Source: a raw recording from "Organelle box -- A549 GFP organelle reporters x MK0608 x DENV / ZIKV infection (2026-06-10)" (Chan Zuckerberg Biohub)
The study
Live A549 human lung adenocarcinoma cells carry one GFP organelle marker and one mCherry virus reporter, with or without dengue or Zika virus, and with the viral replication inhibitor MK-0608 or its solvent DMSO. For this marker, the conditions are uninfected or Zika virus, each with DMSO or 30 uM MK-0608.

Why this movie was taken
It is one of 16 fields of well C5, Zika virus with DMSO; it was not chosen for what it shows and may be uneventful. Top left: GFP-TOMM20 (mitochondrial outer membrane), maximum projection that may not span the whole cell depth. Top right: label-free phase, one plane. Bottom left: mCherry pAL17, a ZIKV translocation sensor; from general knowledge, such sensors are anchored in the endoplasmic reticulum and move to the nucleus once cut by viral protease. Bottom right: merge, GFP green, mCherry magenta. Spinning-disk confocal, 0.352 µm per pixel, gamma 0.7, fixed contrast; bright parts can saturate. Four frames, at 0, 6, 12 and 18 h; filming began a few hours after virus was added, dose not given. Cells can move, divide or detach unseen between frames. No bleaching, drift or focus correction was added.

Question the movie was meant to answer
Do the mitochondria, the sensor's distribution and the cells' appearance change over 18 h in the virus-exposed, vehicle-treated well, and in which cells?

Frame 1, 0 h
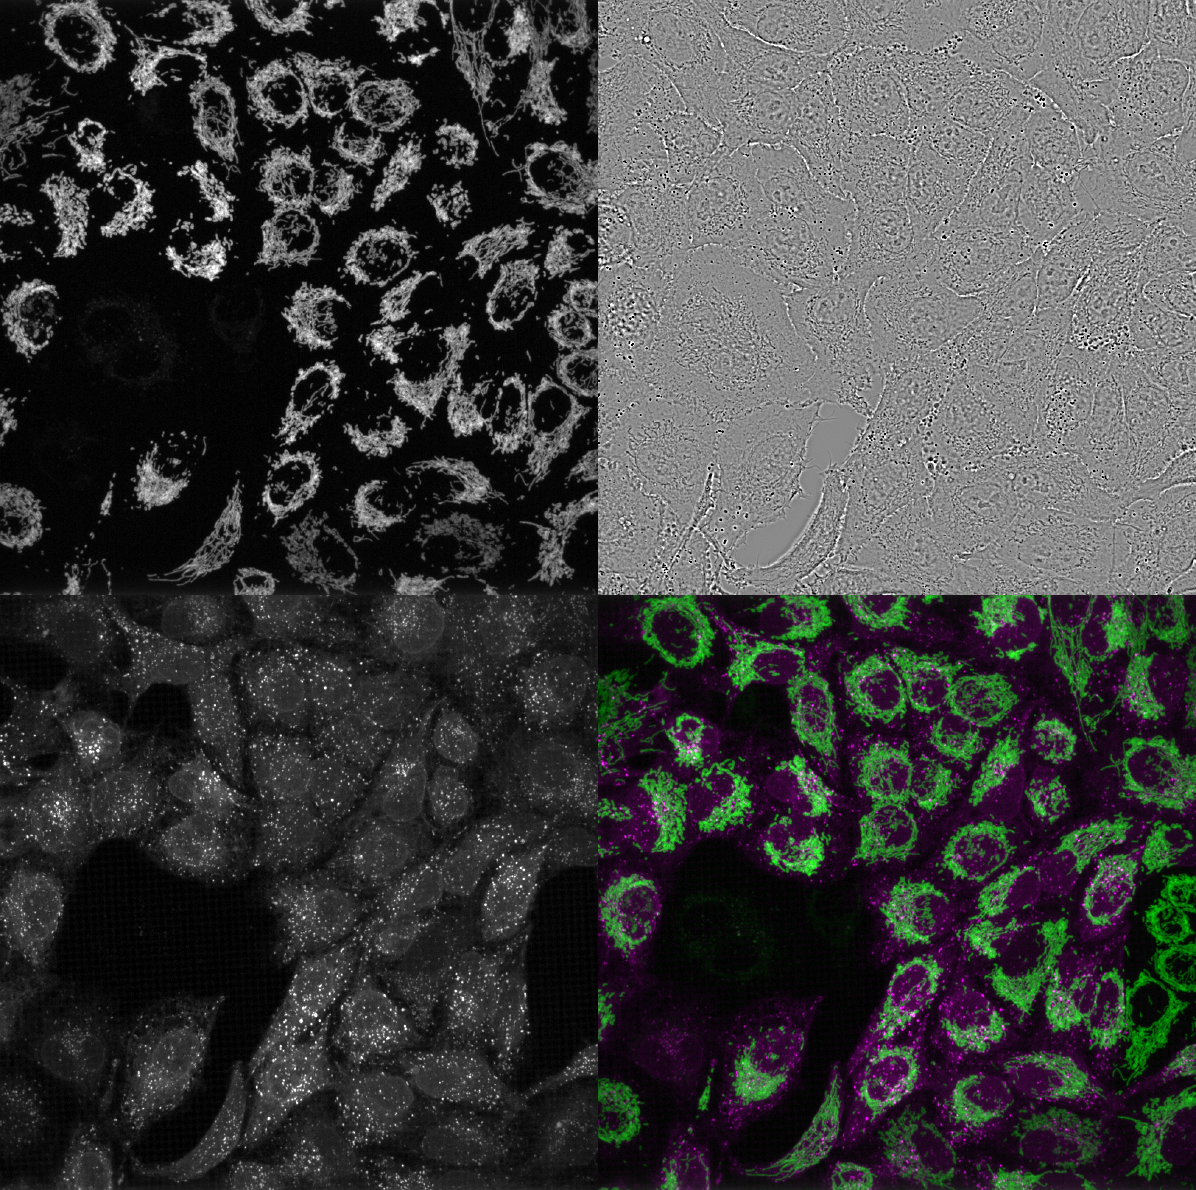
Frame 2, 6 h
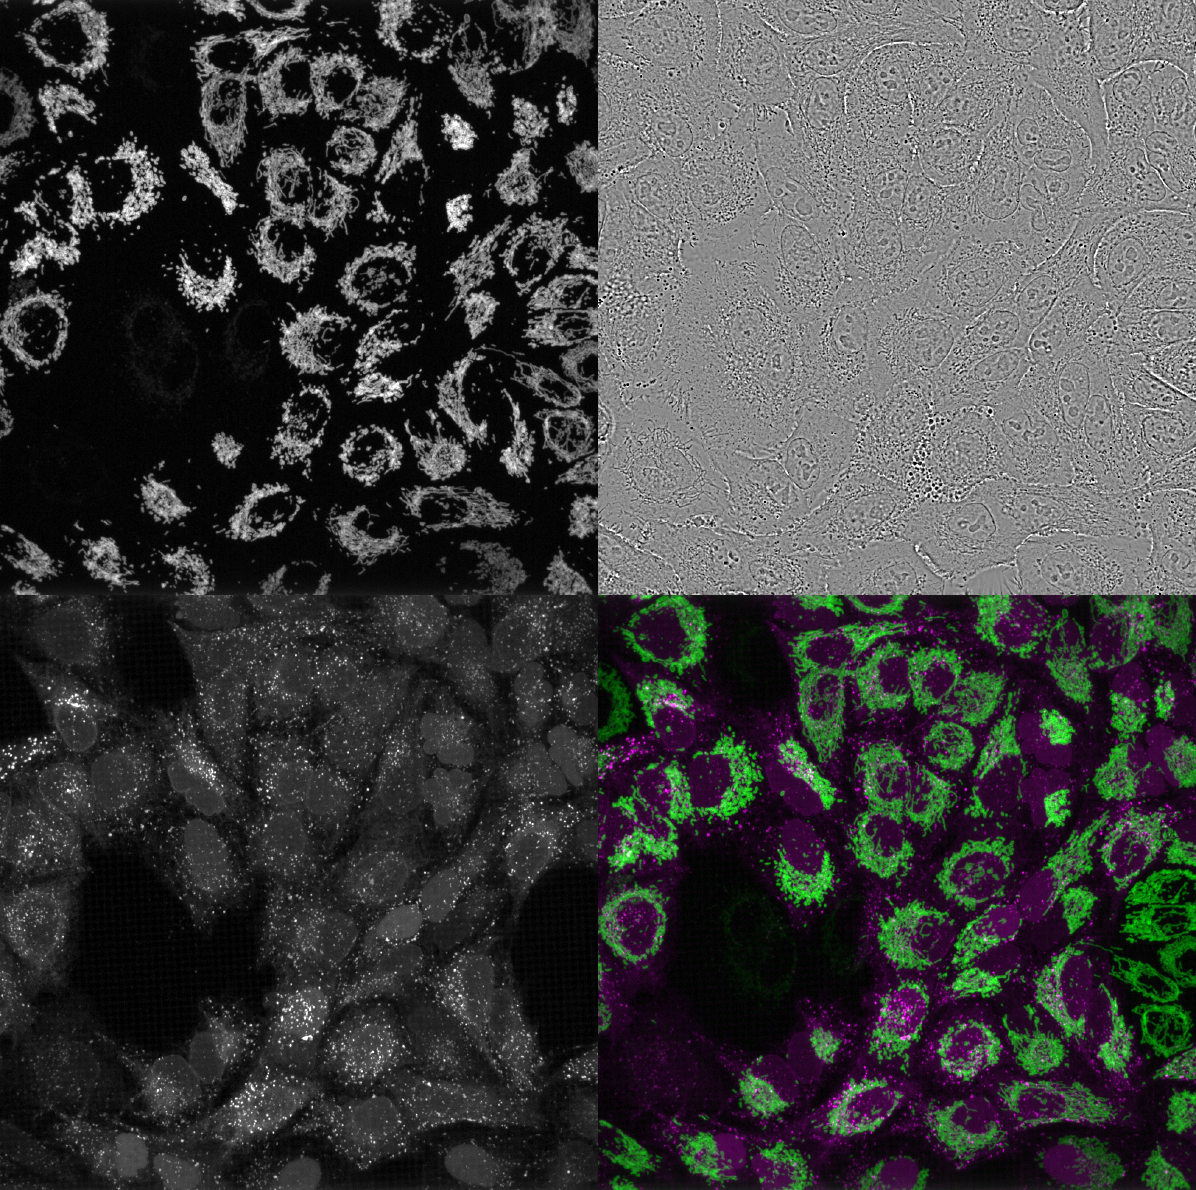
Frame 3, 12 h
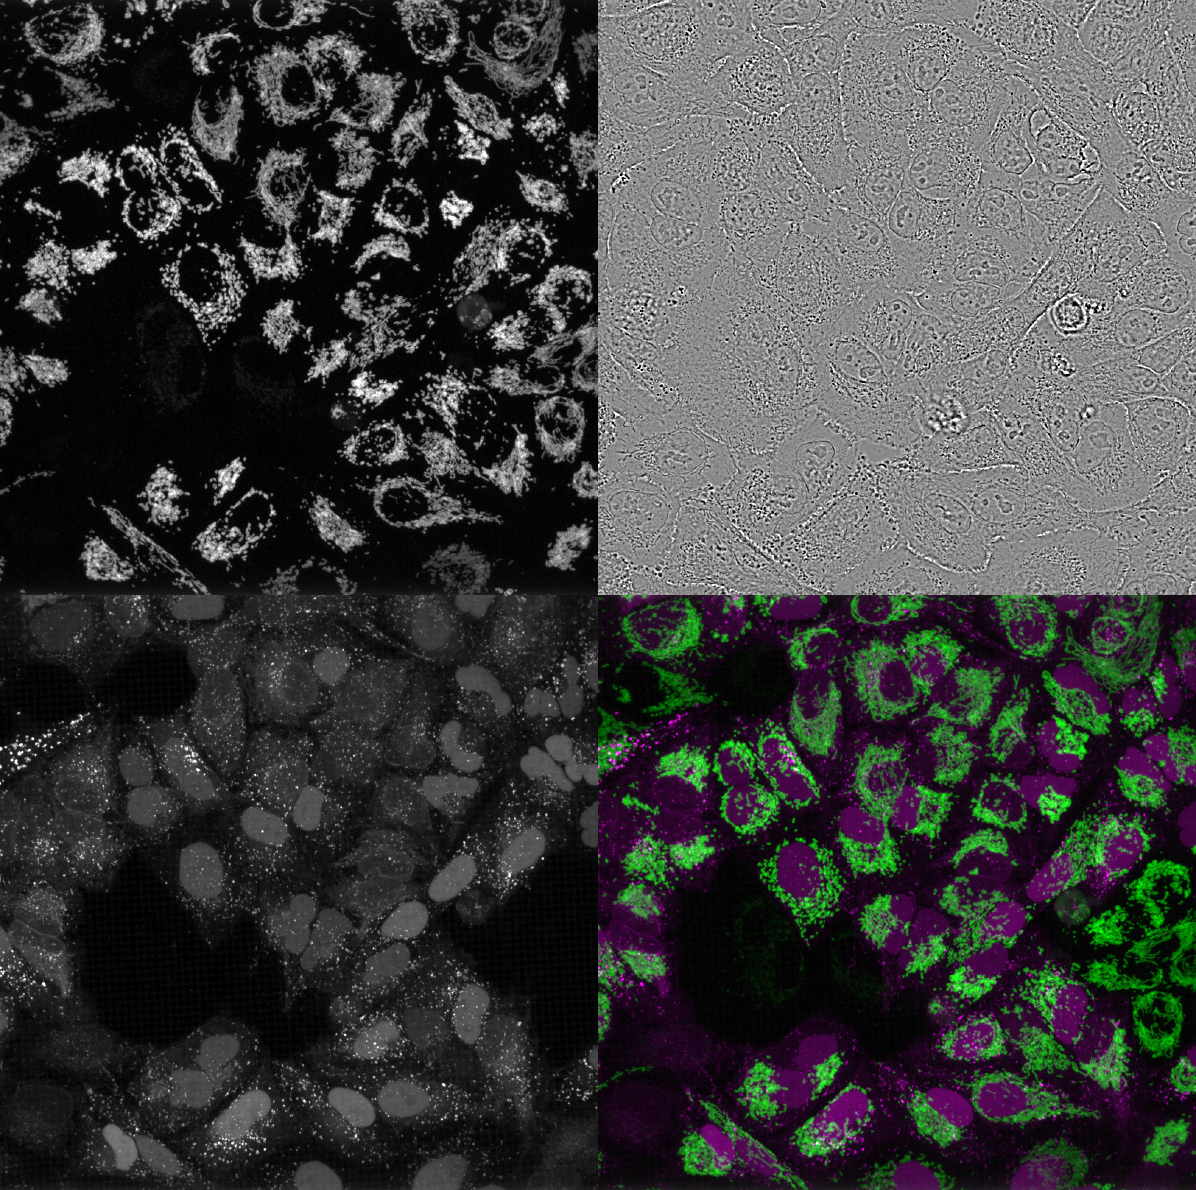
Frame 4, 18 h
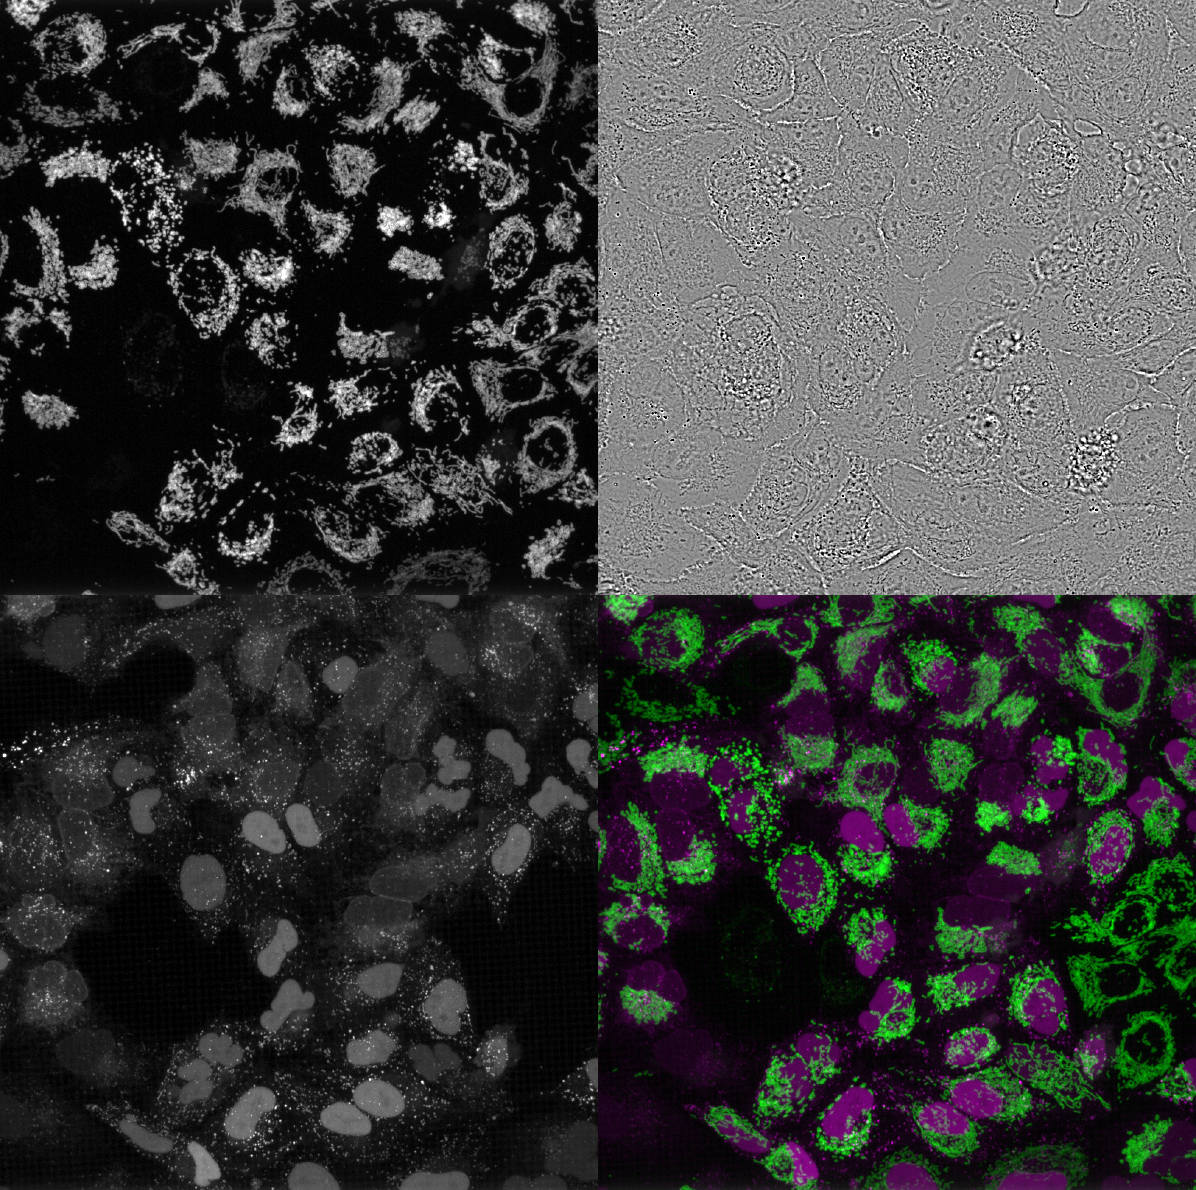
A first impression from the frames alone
Mitochondrial shortening is layer-wide and does not follow the protease reporter cell by cell. Frames and notes: TOMM20 networks become shorter and beaded between 6 and 12 h. Stretches are about a third shorter in this well, with no matching fall in uninfected or MK-0608 fields, yet they are no shorter near bright nuclei than elsewhere. Some tubular networks persist to 18 h. Established: flavivirus infection and innate signalling can both change fusion and fission. Inference: fragmentation may need replication in the well but spread beyond reporter-bright cells, for example through secreted cytokines. It could also begin before enough sensor is cut to see. These two explanations predict different orders of events.

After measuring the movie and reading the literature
Zika mitochondrial disorder tracks the cut-sensor cells
At 18 hours in one Zika-infected well, mitochondria were less thread-like in cells where the virus sensor had been cut than in neighbours with an intact sensor (61 of 66 cut cells fell below the typical uncut cell), although plain length measures did not separate the two.

The first reader saw mitochondria shorten across the Zika well without following the sensor cell by cell. Two tests that this needs could not be completed: tracking single cells, and scoring uncut cells against uninfected cells with the same measure. The conclusions below are therefore limited to cells compared within one well.

Mitochondria do become less thread-like. Local orientation coherence of TOMM20 falls about 11% in 3 of 3 Zika+DMSO fields and 1-5% in three control movies. Focus and GFP level do not explain it. The change is smaller than reported: branch length falls 5-10%, not by a third.

Plain length near and far from bright nuclei is alike at 18 h, so the reader's own comparison holds. But a bright nucleus depends on how much sensor a cell makes as well as how much is cut. Sorting cells by the nuclear-to-cytoplasmic ratio gives another answer for thread order. In two fields, uncut cells average 0.468 and cut cells 0.395 (17 and 39 cells, permutation p=0.0006). I had marked those with mitochondria in view, so in a third field I picked nuclei from the sensor panel only: 0.485 against 0.392 (9 and 27 cells), rho -0.53 over 46 cells. In all, 61 of 66 cut cells lie below the median of uncut cells. Five do not. Rank correlation was not significant in C5_12, and aspect ratio followed the ratio only in C5_8.

Places that end with a bright nucleus lose 0.060-0.076 over 18 h, places far from one 0.014-0.022. The drug-treated field shows the same contrast around its few late bright nuclei. At 6-12 h, however, far places dip as well, so early timing does not separate a direct effect from a shared one.

The likeliest account is a change inside productively infected cells. What is seen is a link between sensor cutting and loss of thread order. Infection was not stained, and cause and mechanism are untested. Because length does not differ by region, part of the effect may be crowding of mitochondria beside lobed nuclei, overlaid by the maximum projection; that could lower coherence without any fission. Separate beads in several cells suggest real fragmentation too. A wholly spreading effect is unlikely but not excluded, and an onset before visible sensor movement remains possible.

The record reports no result. Zika fragmenting mitochondria in step with viral protein per cell is published in neural cells (PMC7785723), with early shortening in trophoblast cells (PMC10539660). Only the live A549 setting is different.

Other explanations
1) Layer-wide bystander shortening: about 10% as the main cause. For: length near and far from bright nuclei is alike; far regions dip at 6-12 h. Against: uncut cells are the most thread-like at 18 h; far regions end only 0.014-0.022 below start. The needed test, uncut cells versus cells of uninfected fields measured the same way, was not run: uncut-cell means 0.45-0.50 and control whole-mask averages 0.435-0.466 are not matched. 
2) Onset before visible sensor translocation: about 20%, compatible with the main explanation. For: coherence is already down 0.021, 0.021, 0.044 at 6 h (controls +0.004, -0.001, -0.008) when 6-8 bright nuclei per field are detected; N/C 2-5 cells are already low in C5_12 and C5_8. Against: many nuclei brighten mildly by 6 h by eye; looking back from 18 h, the near-far sign at 6 h is inconsistent (-0.043, +0.042, +0.004). Single-cell tracking, which this needs, was not done. 
3) Compaction, rounding or lobed nuclei crowding mitochondria, with the maximum projection overlaying them: about 20% as main cause of the coherence difference. It fits the lack of a length difference; separate beads in several cells argue against it as the whole story. 
4) Focus, bleaching, saturation: under 5%; focus ratio does not fall in C5, GFP in the mask is stable, saturation in C5_12 is under 0.1%. 
5) TOMM20-GFP level: unlikely; no correlation with N/C in three fields or with coherence in two (not computed in C5_5).

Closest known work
Nearest: PMC7785723 (opened at passages): ZIKV fragments mitochondria in neural stem cells and SNB-19 at 24 h, severity rising with viral NS1 per cell (text and Figure 2 caption). Same: cell-by-cell link. Differs: fixed neural cells, antibody stain. Left as new here: only the setting, live A549 with a protease sensor and MK-0608. 
PMC7381349 (opened at passages): fragmentation in ZIKV-infected retinal pigment epithelial cells at 48 h; its discussion notes that fission versus fusion differs between cell types and cites DENV blocking fusion in A549. 
PMC10539660 (opened at passages): rounded, shortened mitochondria from 4 h in ZIKV-infected JEG-3 cells, and with NS4A alone; closest for early onset. 
PMC4696832 (abstract only): DENV NS2B3 cleaves mitofusins; mechanism by analogy only. 
PMC9640912 (opened at passages): ER-anchored, protease-released nuclear reporter filmed live with DENV from about 8 h; suggests adding a mitochondrial marker, no mitochondrial result in the passages read.

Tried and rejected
Skeleton length of whole connected objects: clumped mitochondria merge. Hessian blobness: no trend. Near/far regions: blunt, since dim but cut cells are excluded or counted far; length measures there show no difference. Look-back of 18 h nuclei with whole-field registration: cells not individually tracked, inconsistent at 6-12 h. Hand-marking in C5_12 and C5_8 was done with mitochondria in view, so C5_5 was picked from the sensor panel only. Sensor-null GFP cells in C5_12 are tubular at 18 h by eye; their infection state is unknown. Not run: the same per-cell measure in uninfected fields, single-cell tracking, remaining fields.

